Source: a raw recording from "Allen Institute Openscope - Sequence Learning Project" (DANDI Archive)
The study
Head-fixed mice on a running wheel passively watch three 2 s natural movie clips (A, B, C) while a multi-plane two-photon microscope images four visual cortical areas at two depths each. It asks whether cortical neurons come to predict a learned sequence, and whether this is common to several areas.

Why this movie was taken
It is one of many recordings, not chosen for its content. This random-order session follows three A-B-C training sessions. Mouse 690567 (male, 148 days, Cux2-CreERT2;Camk2a-tTA;Ai93) is awake; anteromedial visual cortex (AM), 291 µm deep, 22 min into the session. GCaMP6f in upper-layer excitatory neurons brightens when a cell fires. Left: fluorescence, fixed contrast. Right: same field as dF/F against each pixel's median in this clip, 0% black to +138% white, smoothed more, dim pixels damped; flickering speckle is noise. 142 frames, about 0.42 s apart, each averaging 4 raw frames; 1.21 µm pixels. Stimuli change every 2 s (first onset in clip: A at 0.8 s); grey screens start at 14.8, 32.8, 34.8, 42.8, 46.8, 50.8, 52.8 and 58.9 s. The mouse runs throughout (3 s means 28-56 cm/s). One plane only; motion-corrected by the authors; averaging hides fast events, and a median baseline hides steady activity.

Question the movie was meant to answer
Which cells change in fluorescence, when, and is there any relation to the clips, grey screens or running?

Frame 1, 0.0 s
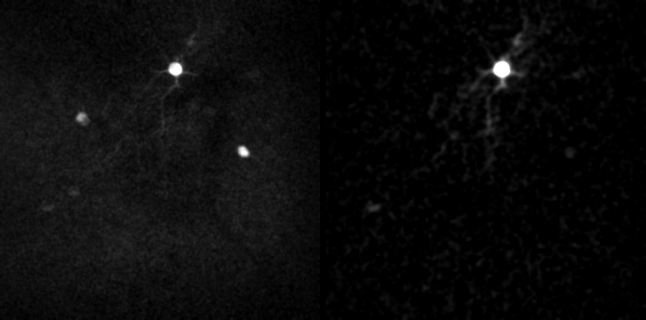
This is a thin optical slice through AM, a higher visual area, in an awake, running mouse. The recorded cells are upper-layer excitatory neurons, which combine visual input with local recurrent input and signals about behavioural state. When such a neuron spikes, voltage-gated channels admit calcium, which binds GCaMP6f and raises its fluorescence. The signal outlasts the spikes by several hundred milliseconds, so it reports recent bursts better than single spikes. The experiment asks whether three sessions of A-B-C training left these cells with responses that depend on the learned order, now that the clips come in random order.

One neuron has already been firing strongly as the clip opens. Its soma is far above its own median in dF/F, and its dendrites are elevated too, out to branches running a hundred micrometres or more across the plane. Spikes propagating back into the dendrites probably carry calcium there, though synaptic input could add to it. Of two other bright somata, one sits near its median; the other, the brightest, is some 17% above its own, possibly still clearing calcium from firing before the recording. Their steady brightness could be steady activity, high indicator content or poor health. A small soma far from the active one is weakly raised. Most of the field is quiet. Clip C has been on for 1.2 s and clip A starts only at 0.8 s, so this firing cannot be a response to clip A.

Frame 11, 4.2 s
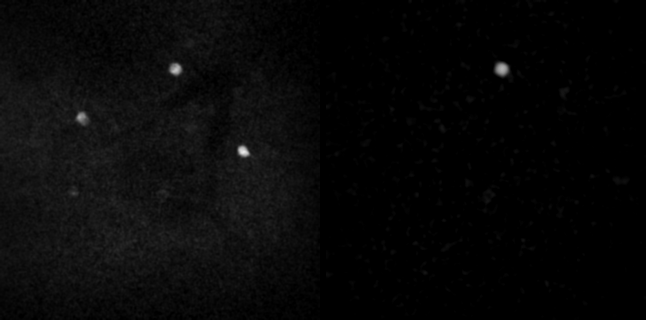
The strongly firing neuron has largely stopped bursting and is clearing its calcium. Its dendritic signal has already halved by 0.4 s, before clip A begins at 0.8 s, is about a third of its starting value by then and reaches background by 1.7 s, so the clip did not cause the decline. The soma falls over seconds, and at 4.2 s it is still well above its median. Thin dendrites have more membrane per volume, so pumps and exchangers empty them sooner, but their weaker signal would also sink into noise first. GCaMP6f usually decays within about a second after a few spikes. A tail this long suggests a heavy calcium load, with buffering and indicator near saturation, or some continued low-rate firing; display clipping hides the early somatic fall.

The decline runs through clip A and its repeat at 2.8 s without a visible rebound. The small distant soma is gone by 0.4 s. The brightest soma also sinks by roughly 15% without dendritic signal, consistent with the end of an earlier calcium tail, while the third holds steady. One other neuron, low in the field, fires weakly at 1.3-1.7 s, within clip A, and is silent by 2.1 s. The mouse runs throughout, so running alone does not sustain the first neuron's firing.

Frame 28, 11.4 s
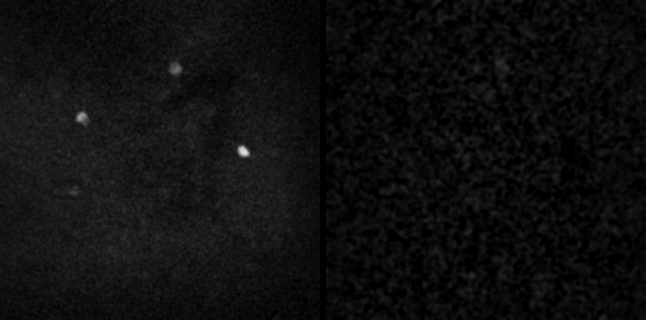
The strongly firing neuron finishes returning to rest: its soma sinks smoothly, with a time constant of about 2.3 s, is faint by 7.6 s and is near its median by 8.8 s. It shows no rebound across the clip A onsets at 4.8 and 6.8 s, so no new strong burst is evident.

Meanwhile another neuron, at the edge of the field, fires briefly. Its soma is up at 5.5 s and near background by 6.7 s, the usual GCaMP6f time course after a short burst. The first cell's long tail therefore probably reflects its own calcium load or lingering spikes. Weak signal also appears on and near one of the steady bright somata at 5.5 s, hinting that this cell can still respond. These rises come about 0.7 s into one showing of clip A; the showings before and after do not evoke them. Two more neurons fire weakly and singly, one at 8.0 s late in clip A and one near the field edge at 9.3 s, 0.5 s into clip C.

At 11.4 s, in clip B, the whole field lifts while the somata stay in place. Vessels and the darkest corner gain as many counts as bright tissue, and clip B gives the same rise in recordings from stationary mice. Light from the display reaching the detector is therefore likelier than brain motion or widespread firing.

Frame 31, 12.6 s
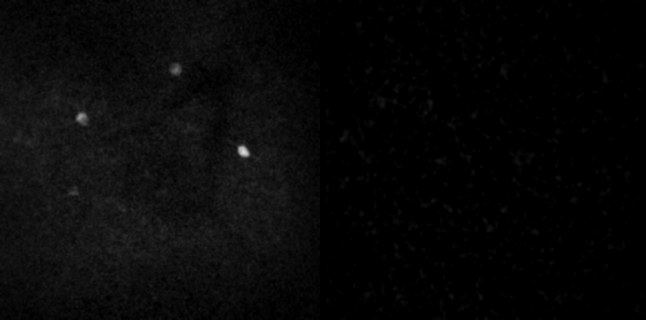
The imaged neurons stay almost silent through clip B, with one brief exception. The first strongly firing neuron remains at rest, and the steady bright somata show no clear transient, so the change to B at 10.8 s has not recruited a strong, lasting response here.

One soma low in the field, near its edge, rises at 12.2 s, about 1.4 s into the clip, in fluorescence as well as dF/F. It is at background just before and just after, but its rise is about seven times its usual fluctuation, so a few spikes are likelier than noise. A cell firing at this point could be picking out a moment in the clip, which later showings of B can test.

The background stays raised to 12.2 s, then falls at 12.6 s until most of the field lies below its median, while the somata stay in place. The drop removes equal counts from tissue, vessels and dark corners, and recordings from stationary mice darken at the same point of clip B. It probably follows the clip's own brightness through light reaching the detector, so it is no sign of cells falling silent together.

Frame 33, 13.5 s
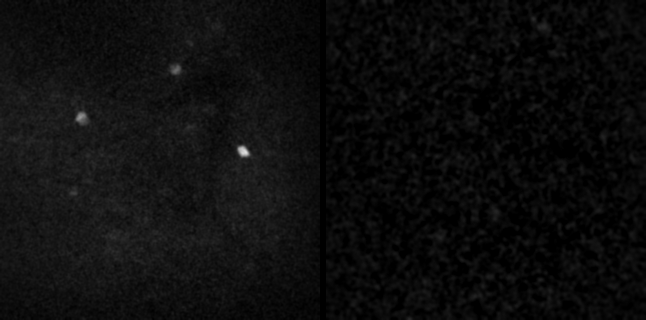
The imaged neurons still show no clear response, even though clip B has started again at 12.8 s. The steady bright somata produce no transient and the first strongly firing neuron stays at rest, so by about 0.7 s after onset the repeat has not evoked a clear burst here. The cell that fired 1.4 s into the first showing is silent too, as expected this early if it follows a later moment of the clip.

The background recovers instead, partly by 13.0 s and well above its median by 13.5 s. It follows the same course as after the previous B onset, adds equal counts everywhere, and the somata do not shift. This is probably light from the clip reaching the detector rather than neuropil activity or brain motion; a small neuropil signal underneath it cannot be excluded.

Faint soma-sized spots at 13.5 s do not stand out from the noise, so they give no good evidence of firing.

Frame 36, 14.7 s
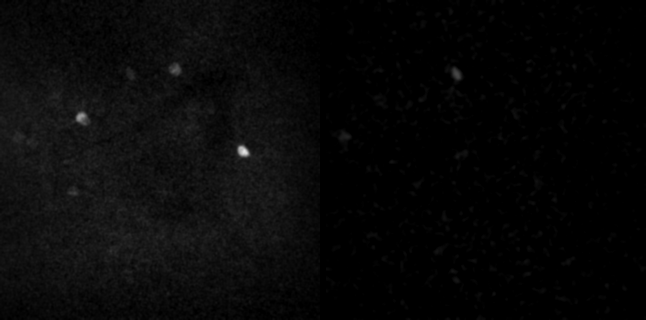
Two neurons have probably just fired, late in the second showing of clip B, which began at 12.8 s. The clearer one, lying between two of the steady bright somata, is indistinguishable from background through 14.3 s and then stands out as a compact soma in both fluorescence and dF/F at 14.7 s. The second, near the field edge, rises more weakly. An abrupt rise within one frame fits a short burst loading GCaMP6f with calcium. No clear dendritic signal accompanies it, so the burst was probably much smaller than the first neuron's.

The background sinks at this point of clip B as it did in the first showing, so it says nothing about these cells, and no lateral shift accompanies their rise. Neither cell fired at the end of the first B, and the neuron that fired 1.4 s into that showing stays silent now, so responses to the same clip are at best unreliable. The grey screen starts at 14.8 s, so it is unlikely to have driven this rise, although frame averaging blurs the exact timing. Late-clip content, expectation of the coming change or spontaneous firing all remain possible.

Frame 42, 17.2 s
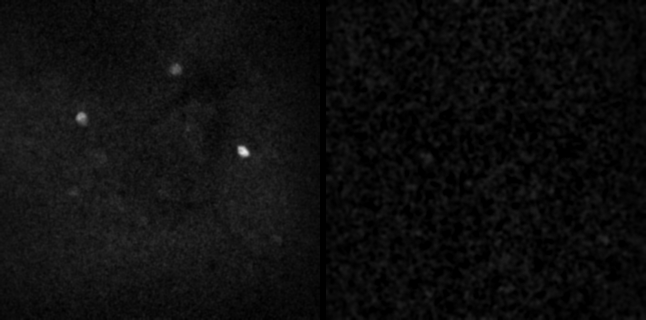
A neuron near one of the steady bright somata fires just after the grey screen replaces clip B at 14.8 s. Its soma is at background at 14.7 s, raised by 15.1 s, strongest at 15.6-16.0 s and nearly back to its median by 17.2 s. GCaMP6f rises faster than this climb, so the cell probably kept spiking for several hundred milliseconds, then stopped while the screen was still grey. The signal stays largely in the soma. The timing fits a response to clip offset, to the luminance change or to a missing clip, but spontaneous firing would look the same; the later grey screens can test this.

A second soma, near the field edge, is just above noise at 15.1-15.6 s. A third, fainter one, visible in fluorescence too, rises at 15.6-16.0 s and is gone by 16.4 s. The clearer cell of 14.7 s weakens by 15.1 s and fades by 15.6 s, as expected after a small burst. The somata keep their positions to within half a micrometre, so sideways motion does not explain the responses. The slight dip at 16.8 s coincides with the return of clip B.

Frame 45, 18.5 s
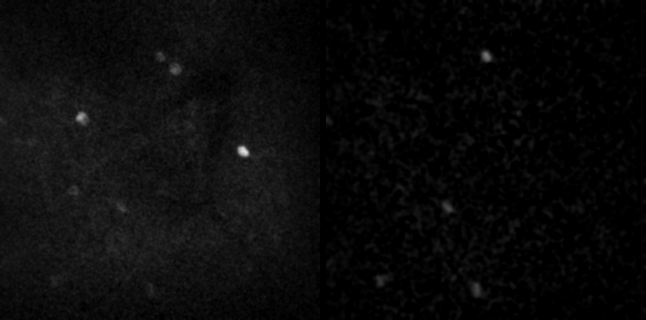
Several neurons have probably just fired together, the first sign in this movie of a small group acting at once. At least four scattered somata, one beside a steady bright soma and three in the lower part of the field, are near background at 17.7 s, up together at 18.1 s and still raised at 18.5 s; most are also visible in fluorescence. The upper cell strengthens slightly, so it probably kept spiking. The steady somata neither shift nor change, which favours firing over motion.

Clip B replaced the grey screen at 16.8 s, so these cells rise 1.3-1.7 s into it. That lag is too long for a simple onset response and fits a shared feature late in the clip, perhaps reinforced by recurrent input. One of the lower cells supports this: it lies where a soma fired 1.4 s into the first B, at 12.2 s. The other three stayed silent at this point of both earlier showings, so the grey screen just before, a brief arousal change or chance synchrony may have helped recruit them. In other work, visual cortical neurons answer natural movies with sparse, precisely timed but unreliable episodes [PMC8397750], which fits this pattern. The neuron that fired during the grey screen has meanwhile returned nearly to rest.

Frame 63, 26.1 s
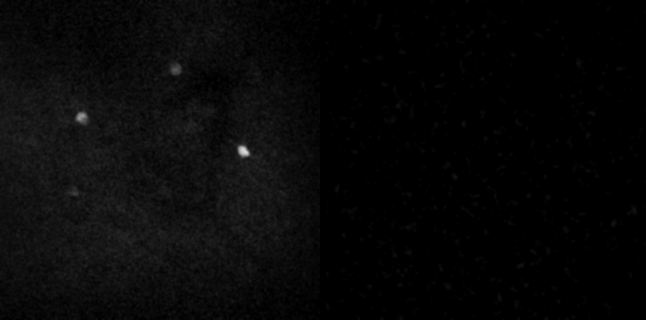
The group that fired together clears its calcium by 19.4 s and then partly re-forms in the next showing of clip B. At 20.2 s, 1.4 s into the clip that began at 18.8 s, two of the lower cells are up again at the same positions, one more strongly than before, and the upper cell shows only a trace. The other neuron that fired at the end of an earlier B, at 14.7 s, also fires again at 18.9 s, just as a showing of B ends. Repeats at the same point of the same clip favour a response to late content of B over a one-off event. It is not reliable, because at 22.3 s, in a third successive B, the group is silent. Adaptation to immediate repetition or a passing change of state could account for that.

When clip A takes over at 22.8 s, activity passes to other cells. A neuron beside the brightest steady soma is raised at 23.6-24.0 s, about 0.8-1.2 s into A, and gone by 24.4 s. Another, in mid-field, is clear at 24.4 s and fading at 24.8 s, while one near the field edge is up at 24.0-24.4 s. Each rises over more than one frame and then decays, as after short bursts. At 26.1 s the imaged cells are quiet.

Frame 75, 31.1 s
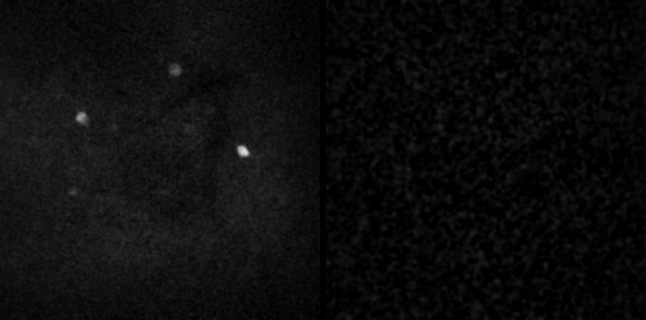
AM activity stays sparse, passing from one neuron to another for less than a second or so at a time. The clearest event is at 27.8 s, when a cell beside the brightest steady soma rises in both dF/F and fluorescence. It is at background at 26.9 s and again at 28.6 s, so it probably fired a short burst about 1 s into the clip A that began at 26.8 s. The signal is elongated, perhaps a soma with a proximal dendrite. It lies where the cell of 23.6 s lay, to within a micrometre or so, and that event also came 0.8-1.2 s into clip A, so this is the same neuron firing at the same point of the same clip. It stays silent in the A showings at 24.8 and 28.8 s, so any such response is unreliable.

Weaker soma-sized rises follow elsewhere at 28.2-28.6 and 29.4 s, faintly visible in fluorescence and gone soon after, consistent with a few spikes each. The group of 18.1 s does not re-form during clip A.

By 31.1 s the whole field has lifted as clip C begins at 30.8 s. The rise is equal everywhere and the somata do not move, so it is probably display light rather than a population response.

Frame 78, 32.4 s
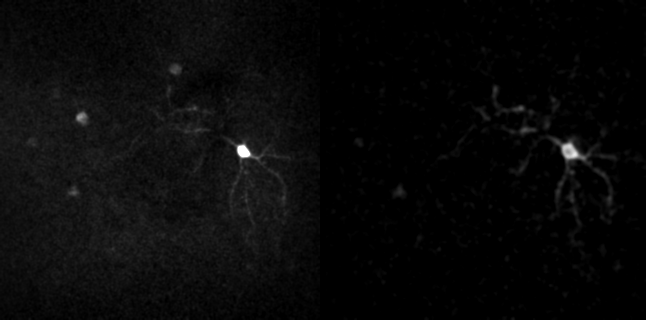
The brightest resting neuron escalates into a strong burst late in clip C. Its soma is already slightly raised at 31.6 s, moderately raised with one faint process at 32.0 s, and by 32.4 s very bright along with dendrites over 100 µm long. The cell probably fired a few spikes, then many more, with back-propagating spikes opening dendritic calcium channels. At 0.42 s per frame, the movie cannot show which compartment led.

At 32.4 s the relative rise is smaller in the middle of the soma than around it. At rest, however, the middle is its brightest part, so indicator does not look excluded from the nucleus. Nuclear calcium may simply be lagging behind cytoplasmic calcium, though light from above and below the nucleus could also fill the resting image.

This is a different neuron from the one bursting at the start, which is still visible at rest. Its resting brightness therefore does not mean it is unresponsive.

Two small somata on the opposite side also rise at 32.0 s; one fades by 32.4 s and the other persists weakly. All this comes 0.8-1.6 s after clip C began at 30.8 s, before the grey screen at 32.8 s, so the grey screen cannot be the cause. A late-clip feature, expectation or spontaneous bursting remain possible.

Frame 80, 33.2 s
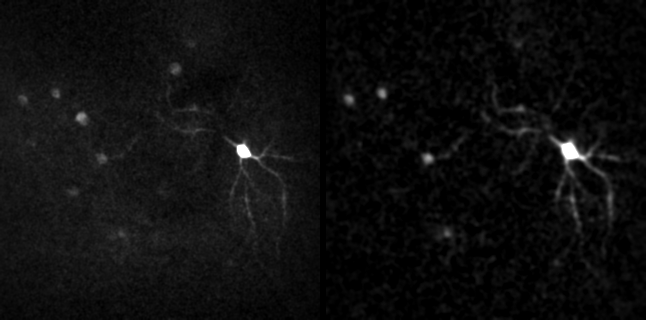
A set of scattered neurons joins in as clip C gives way to the grey screen at 32.8 s, while the large burst continues. One soma beside a steady bright cell is up at 32.8 s. By 33.2 s it is joined by a neighbour nearer the field edge, by another cell with a faint process, probably a dendrite, and more weakly by one lower in the field. All are also visible in fluorescence. The first rise straddles grey onset, and this cell had already risen weakly at 32.0 s, so it may belong to late clip C. The others fit a response to clip offset or to the luminance change, or shared recurrent drive.

Two of them are the same cells that rose at the first clip-to-grey change: the one with the process is the neuron that fired from 15.1 s, and the edge neighbour lies on the faint soma of that time. The clips before grey differed, B then C, so the return of the same cells strengthens the offset idea. The somata do not shift, so they have not moved sideways into view.

The bursting neuron's soma climbs further, and its dimmer centre disappears into display clipping. Its dendrites, near and far, are as bright or brighter than at 32.4 s, so spiking probably continued past that frame.

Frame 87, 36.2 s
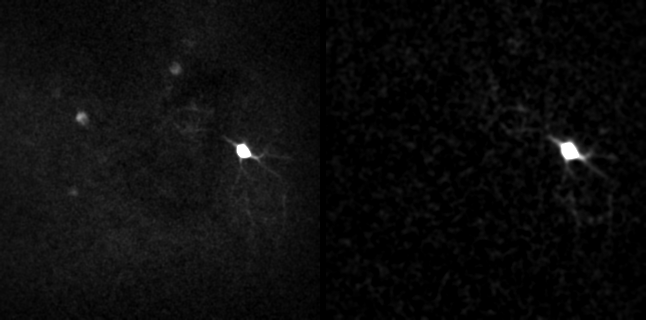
The large bursting neuron keeps firing through the grey period while the smaller cells around it fall silent. Its soma stays saturated on the display, so the best clue is its dendrites. They drop by about 40% at 33.7 s, climb back to nine tenths of their peak by 34.9 s and are still clear at 35.8 s. Thin branches faded within about a second at the start of the movie, in another neuron, so signal lasting this long suggests repeated spiking was reloading them. Branches on both sides of the soma dim and recover together, as expected if spikes invade the whole tree, though axial motion could contribute. By 36.2 s they are below half their peak, so bursting has probably slowed or stopped. With no clip on screen, recurrent input or the cell's own excitability probably sustained it.

The scattered group, briefly joined by another soma at 33.2-34.1 s, declines from about 34.1 s and is nearly gone by 35.3 s. This fits short bursts around clip offset rather than a response to sustained grey. No new cell clearly responds to the second grey period, starting at 34.8 s, which probably brings little visual change.

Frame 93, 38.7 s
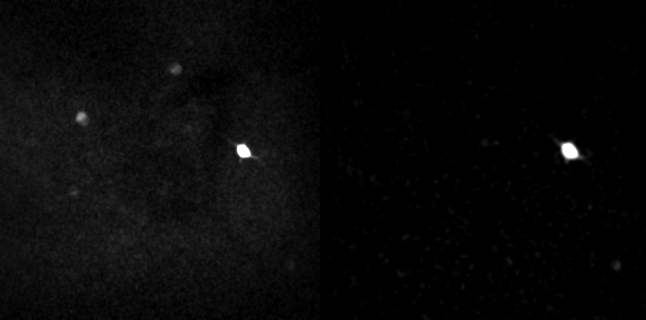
A small set of neurons fires soon after clip C replaces the grey screen at 36.8 s. A cell beside the uppermost steady soma and one near the field edge are at or just above background at 37.0 s, then clearly raised in dF/F and fluorescence at 37.4 s, with weaker spots elsewhere. Both fade over the next two views, as after short bursts. Their lag of about 0.6 s fits a visual response, perhaps strengthened by the preceding grey. The edge cell is the one that rose 0.5 s into clip C at 9.3 s, though it also fired in a clip A at 24.4 s. The cell beside the uppermost soma also fired late in clip B at 18.1 s, so it is not selective for C. The field-wide lift at 37.4 s is probably display light. A different cell near the edge is up at 38.3-38.7 s, 1.5-1.9 s into the clip.

The large neuron clears its dendrites by 37.0 s, confirming a pause or slowing, while its soma remains clipped and heavily loaded. Thin branches reappear at 38.3 s at about a quarter of their earlier peak and are nearly gone by 38.7 s, so another brief burst probably reloaded them. This comes 1.5 s into clip C, close to the 1.6 s of the 32.4 s burst in the same clip. Two events cannot establish tuning, especially in a cell that had been bursting through grey.

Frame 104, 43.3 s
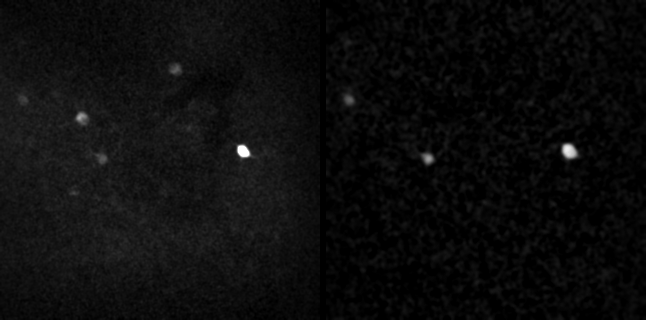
The large bursting neuron has stopped strong firing and is clearing its calcium through clips C and A. Its processes shorten by 40.4 s and are nearly gone by 42.5 s, while the soma drops below display clipping only around 41.7-42.5 s and keeps sinking at 43.3 s. The slow tail resembles that of the other neuron, which burst at the start. Its dendrites do not clearly reload about 1.5 s into the C that begins at 38.8 s, or into the A at 40.8 s, so late clip C does not reliably make it burst.

The edge neuron of 37.4 s fires again at 39.1-40.0 s, about as strongly and again 0.7 s into clip C, which supports a response to that clip's opening. Another soma, in the lower field, rises only at 40.0 s, 1.2 s into C. It lies where a soma was raised at 0.0 s, also 1.2 s into C.

Two other neurons, both absent at 42.5 s, stand out in dF/F and fluorescence at 43.3 s, about 0.5 s after grey replaces clip A. They are the two that rose at 15.1 s and again at 33.2 s. The same pair has now followed B, C and A into grey, which makes a response to clip offset or the luminance change more likely than spontaneous firing. The somata do not shift.

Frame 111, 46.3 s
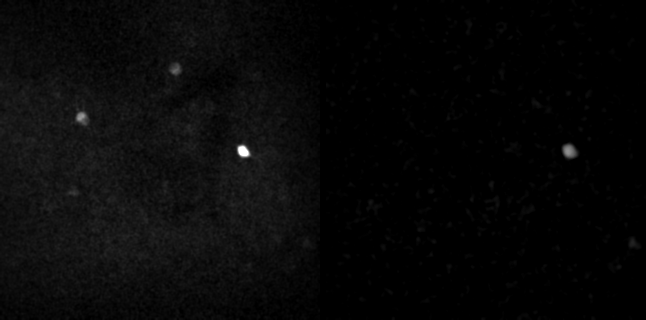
The two neurons that fired around clip offset fall silent and clear their calcium while the screen is still grey. The one nearer the field edge is barely visible at 43.8 s and gone by 44.2 s. The other fades stepwise and is near background by 44.6 s. The steady bright somata do not change with them, which favours brief bursts over motion into focus. As in the earlier grey periods, the cells seem to follow the transition rather than sustained grey.

The large neuron keeps sinking smoothly, with no dendrites and no visible rebound when clip C returns at 44.8 s or by 1.5 s into it. Steady extrusion of a heavy calcium load explains this, though sparse residual spiking could slow it.

Clip C recruits little this time, and the edge neuron that answered its last two showings stays silent. However, a soma in the lower field rises at 45.9 s, 1.1 s into the clip, and is nearly back by 46.3 s. It is the one that rose at 40.0 s, and at 0.0 s, at nearly the same lag in C, so a few spikes tied to that moment of the clip are plausible. Another cell rises at the edge at 46.3 s, where one fired at 5.5 s in clip A, so it is not specific to C.

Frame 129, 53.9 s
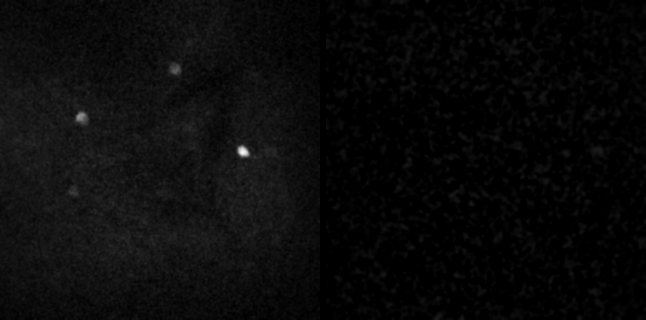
The large bursting neuron finishes clearing its calcium and returns to rest. Its soma sinks steadily across the grey screen at 46.8 s and clip A, is only faintly raised at 51.3-52.6 s and is near its median by 53.9 s. No dendrites reload in these views, so this cell has probably not burst strongly again. Its decay, with a time constant of about 3.1 s, is slower than the 2.3 s of the neuron that burst at the start, which fits longer firing and a heavier calcium load.

A neuron beside the uppermost steady soma rises at 47.5 s, 0.7 s into grey, peaks at 48.0 s and declines smoothly until about 50 s, as after one longer burst. It is the cell that joined the group at 33.7 s, also after C gave way to grey. The edge member of the earlier offset pair rises weakly at 47.5 s too, but its partner, which had fired at three transitions, stays silent.

When the next grey screen starts at 50.8 s, that pair does not respond. A different soma is up at 50.9 s and nearly gone by 51.3 s, and one of the cells that had fired late in clip B is weakly up at 50.5 s, before the change. Offset responses are therefore unreliable or depend on the preceding clip. A faint spot beside the large soma at 52.6 s is too weak to call firing.

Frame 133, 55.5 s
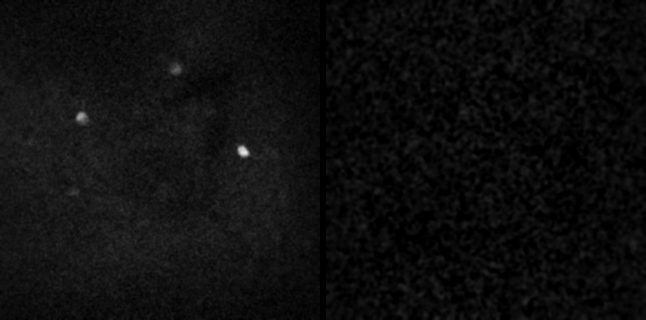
AM is almost silent, with at most one neuron firing weakly while the screen is grey. A faint soma beside the brightest steady cell is slightly raised at 53.9 s, strongest at 54.3 s, still detectable at 55.1 s and gone by 55.5 s. Because it lasts through several views and appears in fluorescence too, a few spikes are likelier than noise. It lies at the spot of 52.6 s that I called too weak, so it may have been firing slowly for two seconds, though slow focal drift could also reveal it. Its peak comes about 1.5 s into grey, before clip B starts at 54.8 s, so the new clip did not trigger it.

Clip B recruits no clear cell by 0.7 s after its onset, as in its earlier showings, when cells fired only later in the clip. A trace beside another steady soma at 54.7 s is too brief and weak to interpret. The large neuron stays at rest.

At 55.5 s the whole field lifts slightly, as it has at this point of every clip B. The somata do not shift, so light from the display is likelier than brain motion or a population response.

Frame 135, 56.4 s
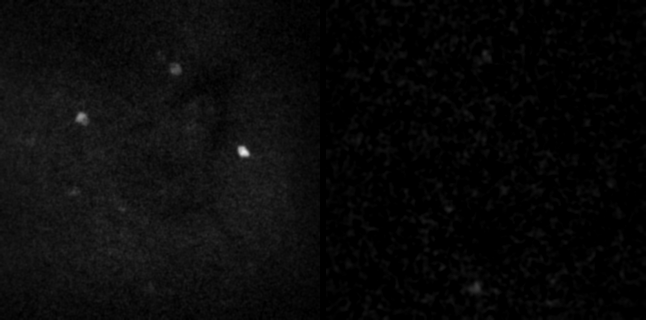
The small group that fired late in clip B at 18.1-18.5 s probably returns in weaker form, late in the clip B that began at 54.8 s. A soma beside the uppermost steady cell, another near the lower edge and a smaller spot between them in the lower field are near background at 56.0 s and raised at 56.4 s, in fluorescence too. All three lie, within a few micrometres, where members of the group lay before, and the lag of 1.6 s matches. The cell near the lower edge is the clearest; the others are close to the noise. A fourth member of the earlier group stays silent.

The lower-edge cell has now fired 1.3-1.8 s into four of six showings of B and hardly at all otherwise, which fits a response to some feature late in this clip. Both full showings of the group followed grey, so release from adaptation may help recruit its partners, but the first B repeat, at 20.2 s, also drew two of them. Because the next change comes only at 56.8 s, it did not trigger these cells. The general darkening at 56.4 s is the usual end of clip B and carries no neural meaning. The large neuron stays at rest.

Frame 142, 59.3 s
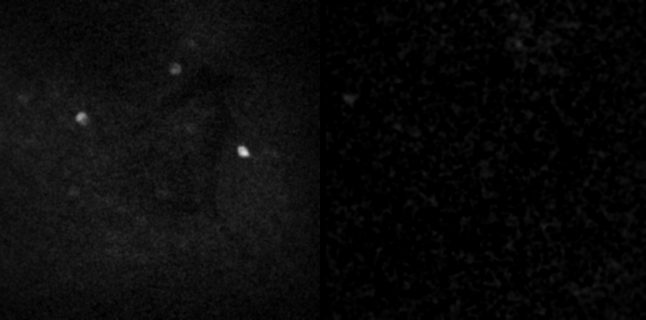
Firing passes briefly through single neurons tied to familiar moments, then a few cells rise faintly as the screen turns grey. The cells of 56.4 s weaken by 56.8 s and are near background by 57.2 s, which fits a few spikes each.

Clip C then begins at 56.9 s. A soma in the lower field, on the side opposite the brightest steady cell, is up at 58.1 s and gone by 58.5 s. It is the one that rose at 0.0, 40.0 and 45.9 s, every time 1.1-1.2 s into C, and in no other clip. Another near the opposite edge peaks at 58.5 s and fades over the next two views. It is the cell of 38.3-38.7 s, again 1.5-1.9 s into C. Both show in fluorescence, so short bursts at preferred moments of the clip are likely.

At 59.3 s, about 0.4 s into grey, the edge cell of the earlier offset pair rises again, and a cell beside the uppermost steady soma is faintly up. That edge cell has now risen after five of six clip-to-grey transitions, weakly at some, while its former partner has followed only three. An offset or luminance response in this cell is therefore fairly well supported; continuous running leaves its influence untested.

